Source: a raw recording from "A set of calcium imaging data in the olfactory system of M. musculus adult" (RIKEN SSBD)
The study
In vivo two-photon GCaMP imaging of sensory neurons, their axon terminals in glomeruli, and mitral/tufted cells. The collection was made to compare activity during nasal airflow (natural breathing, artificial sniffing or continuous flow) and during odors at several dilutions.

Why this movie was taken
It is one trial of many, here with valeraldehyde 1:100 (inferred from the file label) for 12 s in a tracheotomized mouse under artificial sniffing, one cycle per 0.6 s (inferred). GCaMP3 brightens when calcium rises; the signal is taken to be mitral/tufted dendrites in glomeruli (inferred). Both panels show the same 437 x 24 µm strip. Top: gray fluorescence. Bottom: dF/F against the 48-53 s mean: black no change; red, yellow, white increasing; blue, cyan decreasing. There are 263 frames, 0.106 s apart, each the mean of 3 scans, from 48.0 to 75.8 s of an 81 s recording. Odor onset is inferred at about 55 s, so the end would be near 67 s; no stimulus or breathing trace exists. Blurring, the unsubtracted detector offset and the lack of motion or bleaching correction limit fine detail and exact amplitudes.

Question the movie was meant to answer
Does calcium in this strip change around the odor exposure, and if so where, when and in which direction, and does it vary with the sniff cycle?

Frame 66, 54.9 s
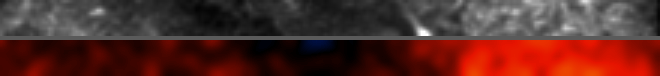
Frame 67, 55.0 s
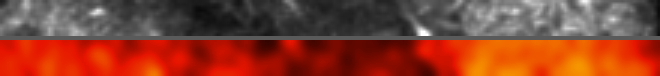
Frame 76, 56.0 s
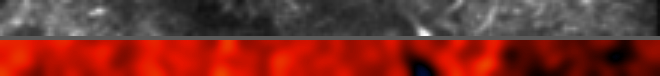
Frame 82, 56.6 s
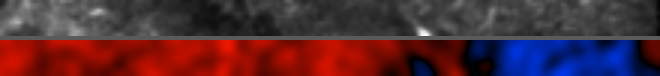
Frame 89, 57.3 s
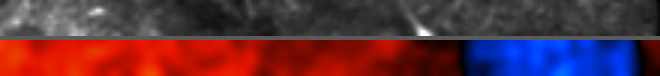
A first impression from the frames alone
Brief onset burst, long silence, then a larger excitation after the odor: possibly a glomerulus that prefers low concentration. Seen: these tufts rise for about 1 s, stay about 20-28% below baseline until 68.0 s, then are released in growing sniff-spaced pulses. They end as a stable train reaching 60-70%, larger than the onset burst (about 55%) and still running at 75.8 s, more than 8 s after the inferred odor end. Inference: one rule could explain all three phases. If drive is greatest at low valeraldehyde, rising concentration passes quickly through the effective range, the full dose silences it, and slow washout holds it in that range for many sniffs. Depolarization block of high-affinity sensory axons would do this, as might strong inhibition at high dose. A single post-inhibitory rebound fits poorly with a 6 s plateau. The slow entry into and long stay in the late phase are not explained by the background.

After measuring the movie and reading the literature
Odor briefly excites, silences, then re-excites a glomerulus
In 4 of 4 repeats of one strong odor in one field of view, a patch of smell-relay dendrites fires for about a second at odor onset, stays below its resting level while the odor lasts, and then fires more strongly than at onset, in step with each sniff, after the odor should have ended; it resembles a published account of very sensitive nose cells overdriven into silence, but the dose test needed to prove that was not possible here.

Untested first: all four movies show one patch, one odor and one dose, with no odor trace, axon imaging or drugs. The sequence is shown; its cause is inferred.

Mitral and tufted cells relay smell from glomeruli, each fed by sensory neurons with one receptor. In 4 of 4 trials, one patch of dendrites answers valeraldehyde in three acts. In the main movie it rises to +56% for about 1.4 s, sits near -25% during the rest of the exposure, and from 68.4 s climbs sniff by sniff to about 70%, still running when the file ends. Late pulses exceed the burst in 4 of 4 (1.22-1.66 times). Averaging, blur, drift, saturation or repeated frames could not make this: neighbouring areas change the opposite way, and drift is at most about 1 um.

While suppressed, the patch loses its own sniff rhythm; the ripple left has its neighbour's timing, as blur would give. At odor onset it leads the left area by 62-100 ms, in 4 of 4 and at three thresholds, though at rest it lags by 74-96 ms. In the late train it lags again. These values are near or below one frame (106 ms), but the sign never changed.

Early response and silence fit a very sensitive glomerulus, as the first reader proposed. The idea is largely published: PMC11633753 describes a brief burst, a fall below baseline and a delayed rebound in the most sensitive glomerulus, finds the rapid drop in sensory axon terminals too, unchanged by GABA-B and D2 antagonists, and models it as depolarization block. I give block with washout about 55%. Inhibition followed by release, favoured by PMC11908152 for similar glomeruli, has about 25%. An amplified airflow response without odor has about 17%.

Several results go against the preferred reading. The published glomerulus lags at strong dose; this one leads. The late train has the resting phase, not the advanced phase of odor onset, at twice the resting amplitude, which suits an airflow gain change. The left area is near baseline within 1-2 s of the inferred odor end. And a thin fibre is over-represented in the burst relative to the late train (ratio 1.15-1.36, shifted controls at most 1.08, 4 of 4), so no single rule covers every process. It may belong to another glomerulus or an interneuron.

What is left as new is small: the timing reversal, the sniff-by-sniff release and the fibre. The source paper could not be reached and may already plot these trials. A weaker dose at this patch would decide: block predicts sustained sniff-locked firing during odor and little afterwards.

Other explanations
1. Strong dose-dependent inhibition within or between glomeruli, then release (about 25%). For: PMC11908152 obtains non-monotonic, high-affinity mitral/tufted glomeruli from inhibition and finds sensitivity correlated with non-monotonicity; the left area is excited throughout the suppression, 4/4. Against: a plateau over 6 s and above the burst is long for simple rebound; PMC11633753 finds the drop in axon terminals under blockers. Not excluded here.
2. Raised gain of the ordinary airflow response after odor, by disinhibition or network after-response, without residual odor (about 17%; raised slightly). For: the late train has the resting phase at twice the resting amplitude, 4/4, unlike odor onset; the left area is then about 4-11% below baseline with its modulation about halved. Against: the odor-driven left area also keeps its resting phase, so unchanged phase does not prove absence of odor.
3. Direct odor inhibition or antagonism at the receptor (about 2%): the burst argues against pure inhibition.
4. Motion, focus, bleaching or splicing (<1%): neighbours change in the opposite direction, 4/4; drift is at most about 1 um.

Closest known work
PMC11633753 (opened) is the nearest. Same: brief onset response, fall below baseline and delayed rebound in mitral/tufted dendrites of the most sensitive glomerulus at strong dose, attributed to depolarization block. Differs: ethyl tiglate and hexyl acetate, GCaMP6f, dose series, and its glomerulus lags at strong dose. Left as new here: valeraldehyde with artificial sniffing; the sniff-by-sniff build-up (not described in the passages read); the onset lead that reverts to the resting lag afterwards; the onset-preferring fibre.
PMC11908152 (opened). Same: decline at high concentration in sensitive mitral/tufted glomeruli. Differs: explained by inhibition, awake, described as not rapid adaptation; no post-odor train in the passages read.
PMC6397952 (opened in part): cells signalling concentration decrements; single units, sniff timescale.
PMC5890244 (opened in part): diverse sister mitral/tufted cells in one glomerulus; first sniff only.
PMC4585128 (not opened; abstract): glomerular habituation traced to peripheral input.

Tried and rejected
- Projection, averaging or excerpting as source: each frame is the mean of 3 scans with 4 um blur, which smears but cannot create a sign reversal lasting 12 s. Blur does explain the ripple left in suppression. The detector offset makes dF/F too small, so percentages are lower limits in size. The 48-53 s reference is stable to 54.8 s. The excerpt ends at 75.8 of 81 s and hides the end of the late train. The 24-um strip hides most of the glomerulus.
- Frame duplication, splicing, saturation: rejected. Drift: at most about 1 um, gradual. The process-brightness check was uninformative, being near saturation.
- Lead as an artefact of threshold or of the fibre: rejected at three fractions of the rise and with the fibre region left out.
- Fibre as local texture: rejected against 26 shifted positions per trial. Its 3-4x contrast gain overstates the effect because the whole patch brightens; the normalised excess is 15-36%.
- Late phase as a test of residual odor: does not discriminate.
- Burst and late maps identical: not so, correlation 0.10-0.40, partly drift and fibre.
- Odor times (55 and 67 s) are inferred, not measured. The first run of a check's test failed on a syntax error.

